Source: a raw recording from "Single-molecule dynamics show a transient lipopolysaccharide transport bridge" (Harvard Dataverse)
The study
The authors film single dye-labelled subunits (LptA, B, C, D or E) of the machine that carries LPS from the inner to the outer membrane in bacteria, inferred to be live Escherichia coli. Other recordings in the collection use induced LptC variants or LpxC inhibition.

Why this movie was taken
It is one of many recordings made to track individual subunits in untreated cells. Yellow to white is labelled LptC, the inner-membrane-anchored subunit (tag and dye unknown), in TIRF, which lights only the side of each cell next to the coverslip. Blue is cell bodies from one inverted phase-contrast still taken about 50 s earlier and repeated in every frame; it cannot show change and may be slightly offset. Single panel, 150 frames, 0.10 s apart, 0 to 15.2 s, the start of a 51 s recording; no stimulus recorded. The field is a spot-rich 30.7 µm crop, 0.080 µm per pixel, lightly smoothed, background-subtracted, fixed contrast, no bleach or drift correction. Spots are diffraction-limited and can vanish by bleaching, blinking or leaving the lit zone; some may be dye on the glass.

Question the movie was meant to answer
How do individual LptC spots behave over time in untreated cells, where are they, and do they move or stay in place?

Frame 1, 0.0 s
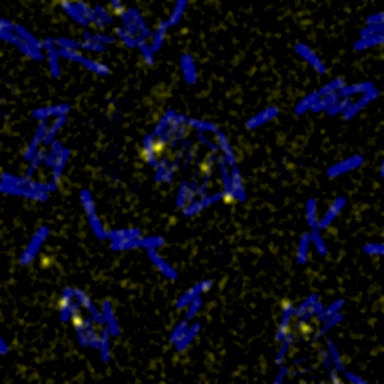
These rod-shaped bacteria, presumably live E. coli lying singly and in small clusters, must keep supplying LPS to the outer leaflet of their outer membrane. Work elsewhere shows how: the ATPase LptB, with LptF and LptG, extracts LPS from the inner membrane. LptC, anchored there by one helix, passes it through its periplasmic domain to LptA, which bridges to LptD and LptE in the outer membrane. An LptC outside a completed bridge should diffuse along the inner membrane, whereas one locked into a bridge should be held nearly still, because outer-membrane proteins barely move. Tracking single LptC molecules therefore probes how often, and for how long, bridges form.

At this moment only about a dozen distinct LptC spots stand above the noise and most cells show none, so the detected molecules are a small subset of the LptC pool, probably through sparse labelling or bleaching. Several lie in or beside the large central cluster, including a close pair at its edge and one near a cell end. Another sits just outside an isolated cell, so it could be dye on glass or reflect offset from the earlier cell image. One frame cannot separate bridged from free LptC; persistence and displacement must do that.

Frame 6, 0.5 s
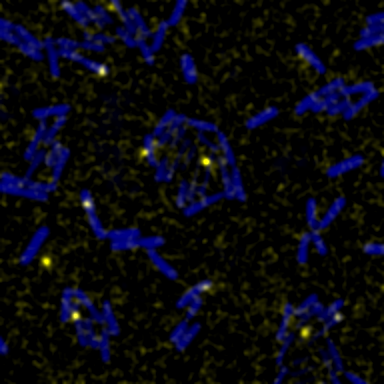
Over this half second the LptC molecules already differ in mobility. The spot inside the large central cluster survives every frame and creeps about half a micrometre, mostly one way. That is slow motion along the membrane, too far for firm anchorage if it is one molecule throughout. Spots in the two lower clusters shift roughly 0.3 to 0.4 µm, whereas LptC near one end of a chained cell, distinct from 0.1 s, holds its place. That one could be locked in a bridge, but 0.4 s is too short to tell.

Other molecules drop out: the spot at the central cluster's lower corner fades within 0.1 s, and the brighter member of the edge pair is gone by 0.3 s. Bleaching, blinking or leaving the lit zone could explain this, as could fast diffusion smearing the signal, so loss does not show bridge disassembly.

The off-cell spot also stays put while flickering, strengthening the suspicion of dye on glass and warning that immobility alone does not prove a bridge.

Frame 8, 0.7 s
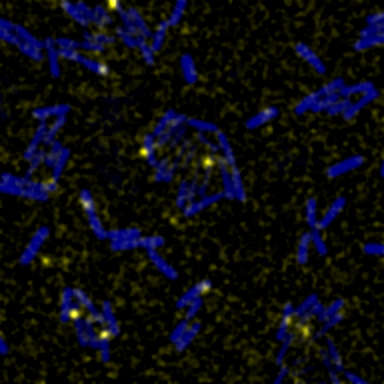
A second LptC molecule becomes detectable in the lower-left cluster: only a faint patch at 0.6 s, it is a compact spot at nearly the same place by 0.7 s. An LptC that stops diffusing fast, perhaps on joining a bridge, would sharpen this way, but a dye leaving a dark state or a molecule entering the lit zone would look the same. Its neighbour shifts only about 0.2 µm, and LptC inside the central cluster advances slightly, then stalls, so its earlier one-way drift is not sustained and fits slow random motion better than transport.

LptC near the end of the chained cell stays within roughly 0.1 µm, extending its confinement to about 0.6 s. That strengthens the case for tethering without identifying the partner. In the lower-right cluster, one spot vanishes within 0.1 s while another dims in place.

The off-cell spot also fades without moving, so dimming alone reveals nothing about LptC release.

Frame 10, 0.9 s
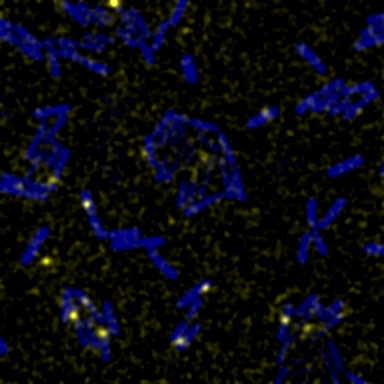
LptC shows two steady molecules, each a candidate for tethering. One, near the end of the chained cell, stays within about 0.1 µm for another 0.2 s, about 0.8 s in all. The other, at the upper tip of the central-lower group, has stayed equally still in every frame since 0.3 s. A bridge to the outer membrane would hold them like this, although no partner is seen.

The slow LptC in the central cluster and its neighbour at the cluster edge both stay bright to 0.8 s, then fall to faint patches by 0.9 s. Such single-frame losses fit one dye bleaching or blinking, or the start of a fast run that smears the signal.

In the lower-left cluster, the recently detected LptC dims at 0.8 s and returns at 0.9 s within roughly 0.2 µm. If it is one molecule, this favours blinking or a brief blur over fresh bridge capture. Another LptC appears at the lower end of the small central-lower group at 0.8 s and persists, so its arrival is equally ambiguous. The off-cell spot rebrightens in place, showing that an immobile dye can flicker.

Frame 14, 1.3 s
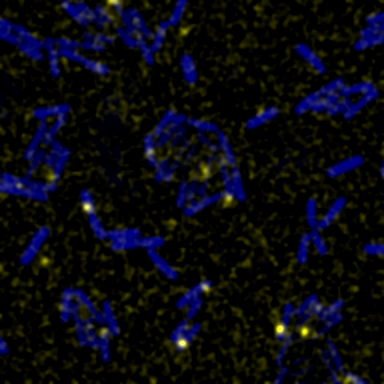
LptC in the lower-right cluster shows the clearest movement: one molecule stays bright throughout while shifting about 0.8 µm, mostly down the side of the group. Steps of roughly 0.2 to 0.35 µm per frame fit a free or only briefly held LptC diffusing in the inner membrane. Its neighbour, which blurs at 0.9 s and is compact again by 1.0 s, has occupied the same place, to within about half a micrometre, since the recording began. That brief blur is better read as a flicker or short excursion than as fresh capture; it then shifts only about 0.2 µm.

LptC at the central cluster's edge, a faint patch at 0.9 s, is bright again there from 1.0 to 1.2 s. If it is the same molecule, its earlier loss was blinking or blur, not bleaching.

In the lower-left cluster one LptC fades as another appears about 1.3 µm away at 1.0 s; a fast run or two molecules would look alike, and both are lost by 1.1 s.

LptC near the end of the chained cell and at the tip of the central-lower group both remain within roughly 0.2 µm, now for about 1.2 and 1.0 s, still consistent with tethering.

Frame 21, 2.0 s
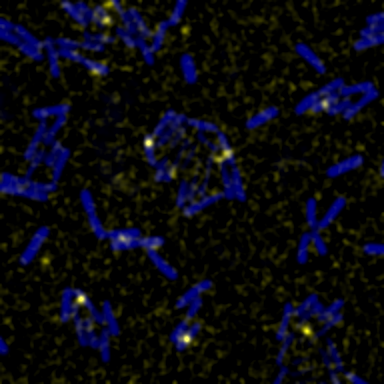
Both steady LptC molecules leave view without first moving off. The one near the end of the chained cell is bright at 1.3 s, dim at 1.4 s and gone by 1.5 s, after about 1.2 s of confinement. The one at the tip of the central-lower group stays within about 0.2 µm until 1.8 s, a hold of at least 1.5 s, and is lost by 1.9 s. Bleaching may have cut both short, so these are minima, not measured bridge lifetimes; release into fast diffusion would also fit.

The compact LptC in the lower-right cluster, in view since 0.0 s, stays within about 0.3 µm here, tighter than the half micrometre it ranged over earlier. It lies on a cell that is only faintly imaged inside the cluster, so a cell-bound molecule is more likely than dye on glass. Its mobile neighbour dims and vanishes by 1.5 s.

In contrast, LptC at the lower end of the central-lower group survives throughout while creeping about 0.5 µm, too far for rigid anchoring, perhaps reflecting slow diffusion or brief holds.

Another LptC appears in the lower-left cluster at 1.7 s and stays put to 2.0 s, with no visible path from the molecule fading about 3 µm away.

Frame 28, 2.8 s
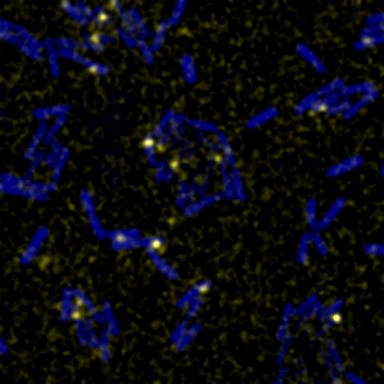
Long-held and briefly seen LptC molecules now coexist, as expected if only some sit in bridges. At the central cluster's outer edge, LptC stays bright within about 0.3 µm for all 0.8 s, and LptC in the lower-left cluster, present since 1.7 s, holds until 2.7 s. Both fit tethering, though slow diffusion remains possible. The lower-left one then dims as another spot appears about 1.1 to 1.3 µm away, so it could have run or been replaced.

In the cell chain below the central cluster, LptC is visible at a junction at 2.1 s, absent at 2.2 and 2.4 s, and back by 2.6 s. It then shifts about 0.4 µm and stops, perhaps a brief hold between moves, if one molecule.

The compact LptC in the lower-right cluster lasts until 2.3 s, completing about 2.3 s in view within roughly 0.6 µm, and is faint by 2.4 s. A spot about 1.8 µm away is already bright beside it at 2.3 s, so the newcomer is probably a separate molecule rather than the same one after a fast run.

In the central-lower group, LptC at opposite ends is visible together at 2.6 s, so that newcomer is separate too.

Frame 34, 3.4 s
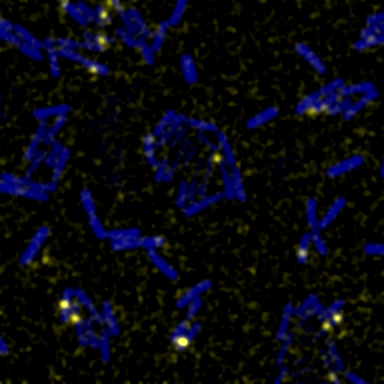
LptC shows both free movement and apparent arrest. In the central-lower group, one molecule travels about 1.1 µm from a cell end along the cell body by 3.3 s, dimming until it is lost at 3.4 s, as expected for LptC diffusing unbridged in the inner membrane. At the opposite end of the group, a diffuse LptC signal seen from 3.0 s contracts into a very bright compact spot by 3.4 s. That could be slowing on capture, or two molecules overlapping.

In the lower-left cluster, LptC appears at the outer edge at 3.0 s and then holds within about 0.1 µm from 3.1 to 3.4 s, a new tethering candidate. LptC inside the right side of the central cluster is a stronger one: it has stayed within about 0.2 µm since 2.2 s, 1.2 s so far. LptC on the lower-right cluster's right arm stays within about 0.3 µm, though it nearly fades at 3.0 to 3.1 s.

The long-held LptC at the central cluster's outer edge drops abruptly to a faint patch at 3.1 s, without first moving, so bleaching or release are equally possible. In the chain, LptC stays within roughly 0.3 µm while fading, extending its hold.

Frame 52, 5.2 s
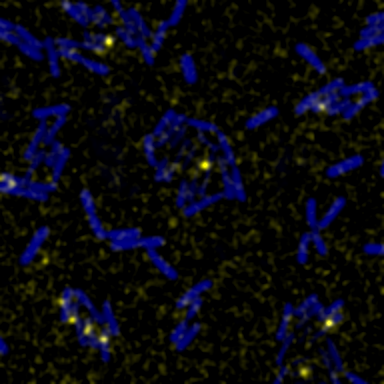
Several LptC molecules now hold long enough to suggest tethering. In the lower-left cluster, LptC at the outer edge remains within roughly 0.4 µm in every frame, extending its hold to about 2.2 s, though it is fading. LptC in the group of cells to the right of the central cluster stays within about 0.3 µm, unbroken since 3.2 s. LptC inside the central cluster's right side and on the lower-right cluster's right arm stay as confined until they are lost after 3.9 and 4.1 s, ending holds of about 1.7 and 1.4 s. All fit LptC held in bridges, though quick replacement at one place would look alike.

In the four-armed group, LptC first shifts about 0.6 µm to the tip of a cell arm by 3.7 s. It then reappears up to 1.8 µm back along the arm by 4.3 s and stays within about 0.5 µm until 4.8 s: diffusion followed by slowing, if it is one molecule.

The very bright LptC spot in the central-lower group is faint at 3.7 s and gone by 4.0 s, so its contraction led to no lasting capture. On the lower-right cluster's right arm, a spot returns at 4.8 s within about 0.4 µm, then shows 0.8 µm away at 5.2 s. Recovery from a dark state or a new arrival would look alike.

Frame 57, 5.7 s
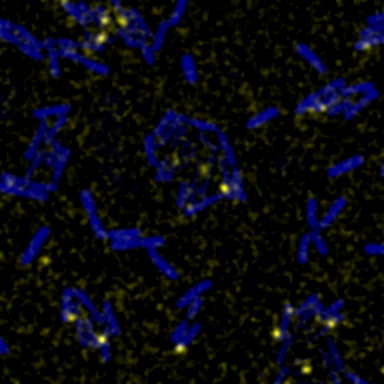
LptC again divides into held and newly detected molecules, and one case bears on blinking. On the lower-right cluster's right arm, LptC nearly vanishes at 5.3 s, then returns to within about 0.2 µm and stays until 5.7 s. A dark dye or a brief blur of one confined molecule explains so short a gap most simply, though replacement remains possible.

LptC in the group to the right of the central cluster is now the longest tight hold: it stays within roughly 0.3 µm in every frame, about 2.5 s since 3.2 s, flickering without a lasting loss of brightness. The lower-left outer-edge LptC is lost by 5.5 s without moving off, so its 2.4 s hold is a minimum.

Inside the central cluster, one LptC stays put to 5.5 s and fades in place. Its remnant coexists with LptC appearing about 2.4 µm away at 5.6 s, so these are probably separate molecules. Another LptC appears on the cluster's left side at 5.3 s and stays within about 0.3 µm, dimming by 5.7 s. In the top cluster, LptC barely moves until 5.4 s, then shifts roughly 0.6 µm, possibly release into slow diffusion.

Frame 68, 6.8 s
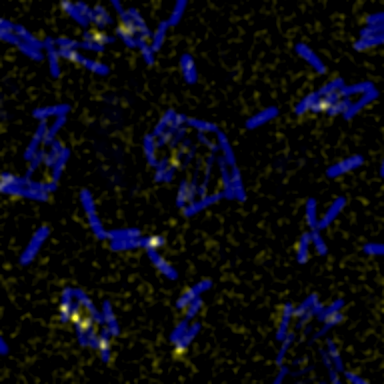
LptC now often reappears near where it was lost, which fits held molecules whose dyes blink, although another LptC entering the same narrow strip of lit membrane would look alike. In the lower-left cluster, LptC is bright at 5.9 s, missing from that place at 6.3 s while a spot shines about 1.1 µm away, and by 6.8 s both sites are occupied together. Two separate molecules explain this better than one jumping back and forth. A third LptC at the cluster's lower corner shifts about 0.4 µm by 6.4 s, nearly disappears at 6.6 s and returns.

At the lower end of the central-lower group, LptC swells in brightness at 6.1 s, probably from two overlapping molecules, vanishes by 6.2 s and is back at 6.4 s.

LptC to the right of the central cluster holds tightly to 5.8 s, at least 2.6 s. It then loosens, ranging over about 0.5 µm with a near-loss at 6.1 to 6.2 s, as a molecule freed into slow diffusion might.

LptC inside the central cluster's left side brightens again by 6.1 s within about 0.3 µm of its place at 5.3 s. The lower-right cluster's three bright spots all fade by 5.9 s, and two return within about 0.4 µm by 6.1 s. LptC at the chain junction, near where it sat at 2.7 to 4.3 s, appears only at 6.8 s, so its arrival route is unknown.

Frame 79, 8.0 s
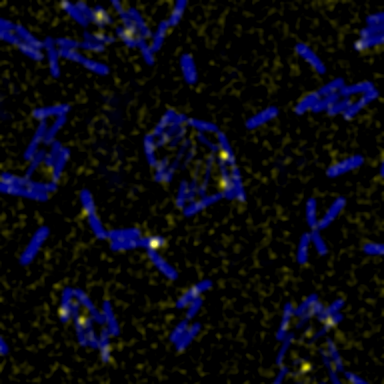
LptC returns to the same place after longer dark gaps, which would fit lasting sites along the envelope without proving them. In the chain of cells below the central cluster, the bright LptC is lost at 7.0 s, when faint patches lie about 0.4 and 1.8 µm away. Nothing shows from 7.2 to 7.5 s, then LptC is back within roughly 0.1 µm and very bright by 8.0 s. A blinking dye on a bridged molecule fits, but so does one LptC departing and another arriving. Chance is a real rival, because cells are narrow and many short-lived spots share them. LptC in the lower-right cluster likewise vanishes at 7.5 s and returns within about 0.4 µm, a looser match.

LptC to the right of the central cluster, in view almost continuously since 3.2 s, is lost after 7.2 s, having ranged over about 0.6 µm since its tight hold ended.

In the lower-left cluster, outer-edge LptC stays within about 0.3 µm for 1.2 s, flickering throughout. LptC inside the central cluster's left side wanders up to 0.6 µm before its loss by 7.8 s, which weakens its case for tethering. Two LptC molecules appear on that cluster's right side, about 2.3 µm apart.

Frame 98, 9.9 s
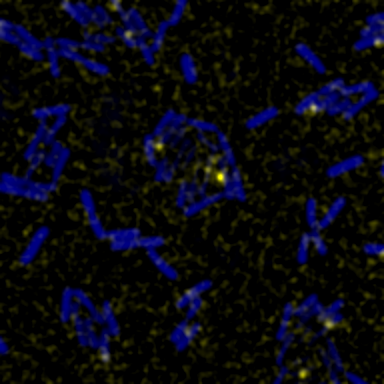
LptC reappears near earlier places at several sites, while one lower-right molecule holds steadily. On a faintly imaged cell in the lower part of that cluster, LptC stays within about 0.2 µm in every frame until 8.9 s, about 1.2 s since 7.7 s, a new tethering candidate. In the cluster's upper arm, LptC shows at 8.0, 8.3, 9.3 and 9.9 s within about 0.3 µm, but not at 8.6, 9.0 or 9.6 s.

On the central cluster's right side, the lower LptC dims by 8.3 s and only patches near the noise mark its place from 8.5 to 9.1 s. It is clear again from 9.2 s within roughly 0.2 µm and bright by 9.9 s. Blinking or partial blur of one bridged molecule fits both recurrences, though a second LptC arriving could also explain them.

LptC in the chain below that cluster is gone by 8.2 s and stays absent, so its return was brief; bleaching or release would look alike.

At the lower-left cluster's lower corner, LptC stays in view from 8.2 to 9.9 s yet ranges over about 0.8 µm, more like slow diffusion or repeated short holds than firm anchoring.

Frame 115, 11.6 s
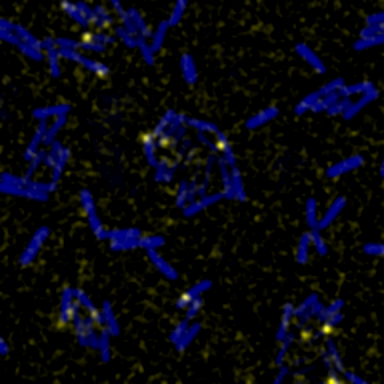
LptC in the central-lower group now gives a possible view of arrest. A faint signal shifts about 0.5 µm along the upper cell between 9.9 and 10.4 s, then brightens and stays within roughly 0.1 µm in every frame to 11.6 s. A diffusing LptC locked into a bridge should sharpen and stop like this, although the approaching signal is barely above noise and could be another molecule.

On the central cluster's left side, LptC holds within about 0.4 µm to 10.9 s and vanishes by 11.0 s. A second, bright LptC lay beside it at the outer edge at 10.4 s, fading by 10.6 s, so at least two molecules were there. By 11.6 s two spots again lie 1.5 µm apart, the outer one near that earlier edge position. The right-side LptC disappears between 10.3 and 10.5 s, ending a clear hold of about 1.1 s.

In the lower-right cluster, no bright LptC shows at 11.3 s. By 11.6 s LptC is back near two earlier positions, consistent with blinking or fresh docking, but loosely enough (up to about 0.6 µm) that diffusing newcomers remain possible.

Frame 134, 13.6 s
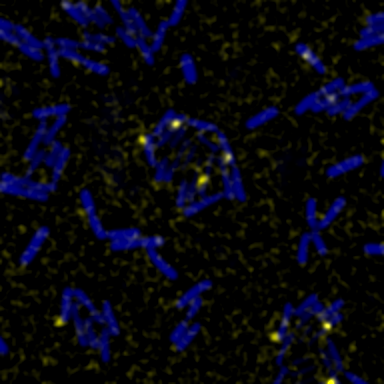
LptC in the central-lower group loses its apparent hold: the molecule on the upper cell dims by 11.9 s and is only a faint patch by 12.2 s, without clearly moving off. That leaves a visible hold of roughly 1.4 to 1.7 s, a minimum because bleaching could have ended it. A second bright LptC on the lower cell overlaps with it at 11.9 s, so it did not run there.

The central cluster shows almost no LptC from 11.9 to 12.7 s, apart from a brief spot at 12.3 s, then fills again. Two molecules are present by 13.0 s and stay within about 0.1 and 0.3 µm to 13.6 s, while outer-left LptC returns by 13.2 s within roughly 0.2 µm of its old place. At the chain junction, LptC reappears at 13.4 s within about 0.2 µm of where it sat at 2.7 to 4.3 s and around 8 s. Blinking, fresh docking or chance arrivals on narrow cells would fit these returns.

In the lower-right cluster, LptC is back in the upper arm by 13.6 s within about 0.3 µm after at least 1.1 s unseen. Its lowest LptC holds nearly still over 2 s, apart from about 0.4 s unseen around 12.6 s, again suggesting a blinking tethered molecule, though another could have taken its place.

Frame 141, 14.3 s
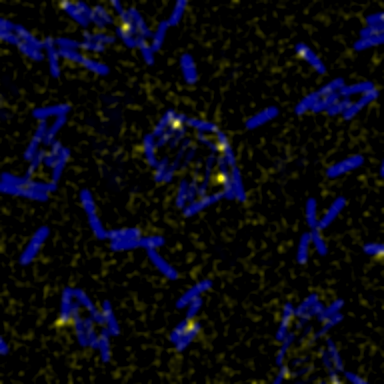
LptC in the central cluster now shows stillness, slow motion and molecular turnover side by side. At the upper edge, one molecule stays bright within about 0.1 µm throughout, extending the best current tethering candidate. On the right side, LptC dims at 14.1 s, then brightens by 14.3 s about 0.9 µm along the curved row of cells, as expected for diffusion in the inner membrane if it is one molecule.

The interior LptC holds still until 14.1 s and vanishes by 14.2 s. A newcomer 1.6 µm away already coexists with it at 14.1 s, so this is not one molecule jumping. Outer-left LptC drifts roughly 0.6 µm before fading, which weakens the earlier case that it is bridged.

In the central-lower group, LptC appears at 13.8 s, nearly disappears by 14.1 s and returns within about 0.2 µm at 14.2 s, consistent with a blinking tethered molecule or fresh docking. The lower-right cluster's two upper LptC molecules are lost by 13.8 s.

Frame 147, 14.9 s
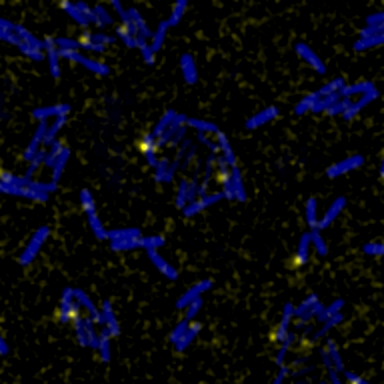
LptC in the four-armed group gives a compact example of apparent tethering with a flickering signal. It appears at a cell end at 14.6 s, almost disappears at 14.8 s and returns at 14.9 s within about 0.2 µm. A blinking or briefly blurred dye on one held molecule fits so short a gap better than replacement, though its arrival was unseen.

In the central cluster, the upper-edge LptC dims from 14.4 s and is gone by 14.6 s without moving off, so its hold of about 1.7 s is a minimum. Outer-left LptC is missing only at 14.3 s and is back at 14.4 s within about 0.1 µm, so it is probably the molecule that had been drifting there since 13.0 s. It now stays within about 0.3 µm, so slow diffusion has given way to a pause, perhaps capture. The lower right-side LptC is equally confined but dim by 14.9 s.

In the lower-left cluster, two LptC molecules about 0.9 µm apart flicker unequally, so shifting brightness between these places need not mean movement.

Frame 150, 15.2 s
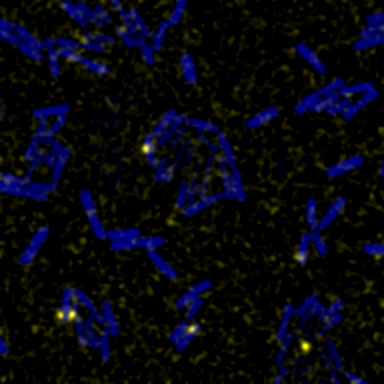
LptC in the lower-left cluster now shows clear co-occupancy: molecules about 0.9 µm apart both stay in view, each within roughly 0.3 µm, and the outer one brightens until they nearly match by 15.2 s. They look like two independently held molecules, possibly in separate bridges.

LptC at the central cluster's outer left also stays within about 0.3 µm, extending its pause after the earlier drift to 0.8 s. The right-side molecule is gone by 15.0 s. In the four-armed group, LptC dims while creeping about 0.4 µm along the cell from its end, which weakens its case for firm tethering.

LptC inside the lower-right cluster brightens within about 0.3 µm as its outer neighbour vanishes at 15.1 s. Both were visible at 15.0 s, so neither became the other. In the central-lower group, LptC nearly disappears at 15.1 s and returns within 0.3 µm, again fitting blinking.

Over these 15 s, LptC both moves and pauses, mostly at cells, but bleaching and blinking hide true bridge lifetimes.

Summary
To deliver LPS, LptB, LptF and LptG extract it from the inner membrane. LptC, anchored there, passes it through LptA to LptD and LptE in the outer membrane (known from other work, PMC9972910). A completed bridge should hold LptC nearly still, as another cross-envelope link does for the inner-membrane protein TolA (PMC5852019), while unbridged LptC should diffuse. Only a sparse subset of LptC was detectable, mostly at or beside cells, and it behaved in mixed ways. Some molecules moved: one shifted about 0.8 µm by 1.3 s, and another travelled about 1.1 µm along a cell by 3.3 s. Others stayed nearly still: near the end of a chained cell for about 1.2 s, at the lower-left cluster's edge for about 2.4 s until 5.4 s, and in the group to the right of the central cluster for about 2.6 s from 3.2 s, before wandering until 7.2 s. LptC often vanished without moving off and reappeared nearby, consistent with blinking, fresh docking or chance. Bright spots thinned from about 12 to about 7 per frame between the first 5 s and 8 to 13 s, then partly recovered, as partial bleaching with turnover would give. At 15.2 s, two LptC molecules were still side by side in the lower-left cluster.

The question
Partly. LptC molecules differ: some move about 1 µm along cells (0.9 to 1.3 s, 2.8 to 3.3 s), others creep 0.4 to 0.8 µm, and others stay within 0.1 to 0.4 µm for one to two and a half seconds (0.3 to 1.8 s, 3.0 to 5.4 s, 3.2 to 5.8 s, 10.4 to 11.9 s). About 85% of detections lie on or close to cells, which cover about a quarter of the field. Confinement fits bridging, but no partner was labelled and dye on glass can also be still. Bleaching, blinking and crowding blur identities, so the holds are minimum visible times, not bridge lifetimes. Fast LptC may smear out of view, so the mobile fraction is probably underestimated.

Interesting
First, an off-cell spot beside an isolated cell stays within about 0.1 µm, flickering, until 6.4 s and is then gone. If it is one dye on glass, it outlasted every steady LptC hold, so some LptC losses may be release rather than bleaching. In another untreated LptC recording an off-cell spot stayed still for about 10 s, but a spot at a cell edge lasted nearly 9 s. Confidence is low. Measuring many fixed dyes, or varying the frame interval, would test this.

Second, LptC returns to one junction in the cell chain (2.7 to 4.3, 6.8 to 6.9, 7.8 to 8.1 and 13.4 to 13.8 s) within about 0.3 µm, perhaps a lasting docking site. Across the field, 37 of 161 spots lasting at least three frames appeared within 0.24 µm of one lost a second or more earlier. Shuffling positions within cells gave 16 to 30, depending on how tightly cells were outlined, so recurrence is at best modestly above chance. Confidence is low. Co-imaging LptD there would test it.

Third, LptC inside the lower-right cluster, which could seem off-cell, falls mainly on separate, faintly imaged cells (0.0 to 2.3 s on one, 7.7 to 8.9 s on another). The faintness inside packed clusters is probably a limit of the cell image, so these spots are probably cell-bound. Confidence is moderate. Simultaneous membrane staining would settle it.

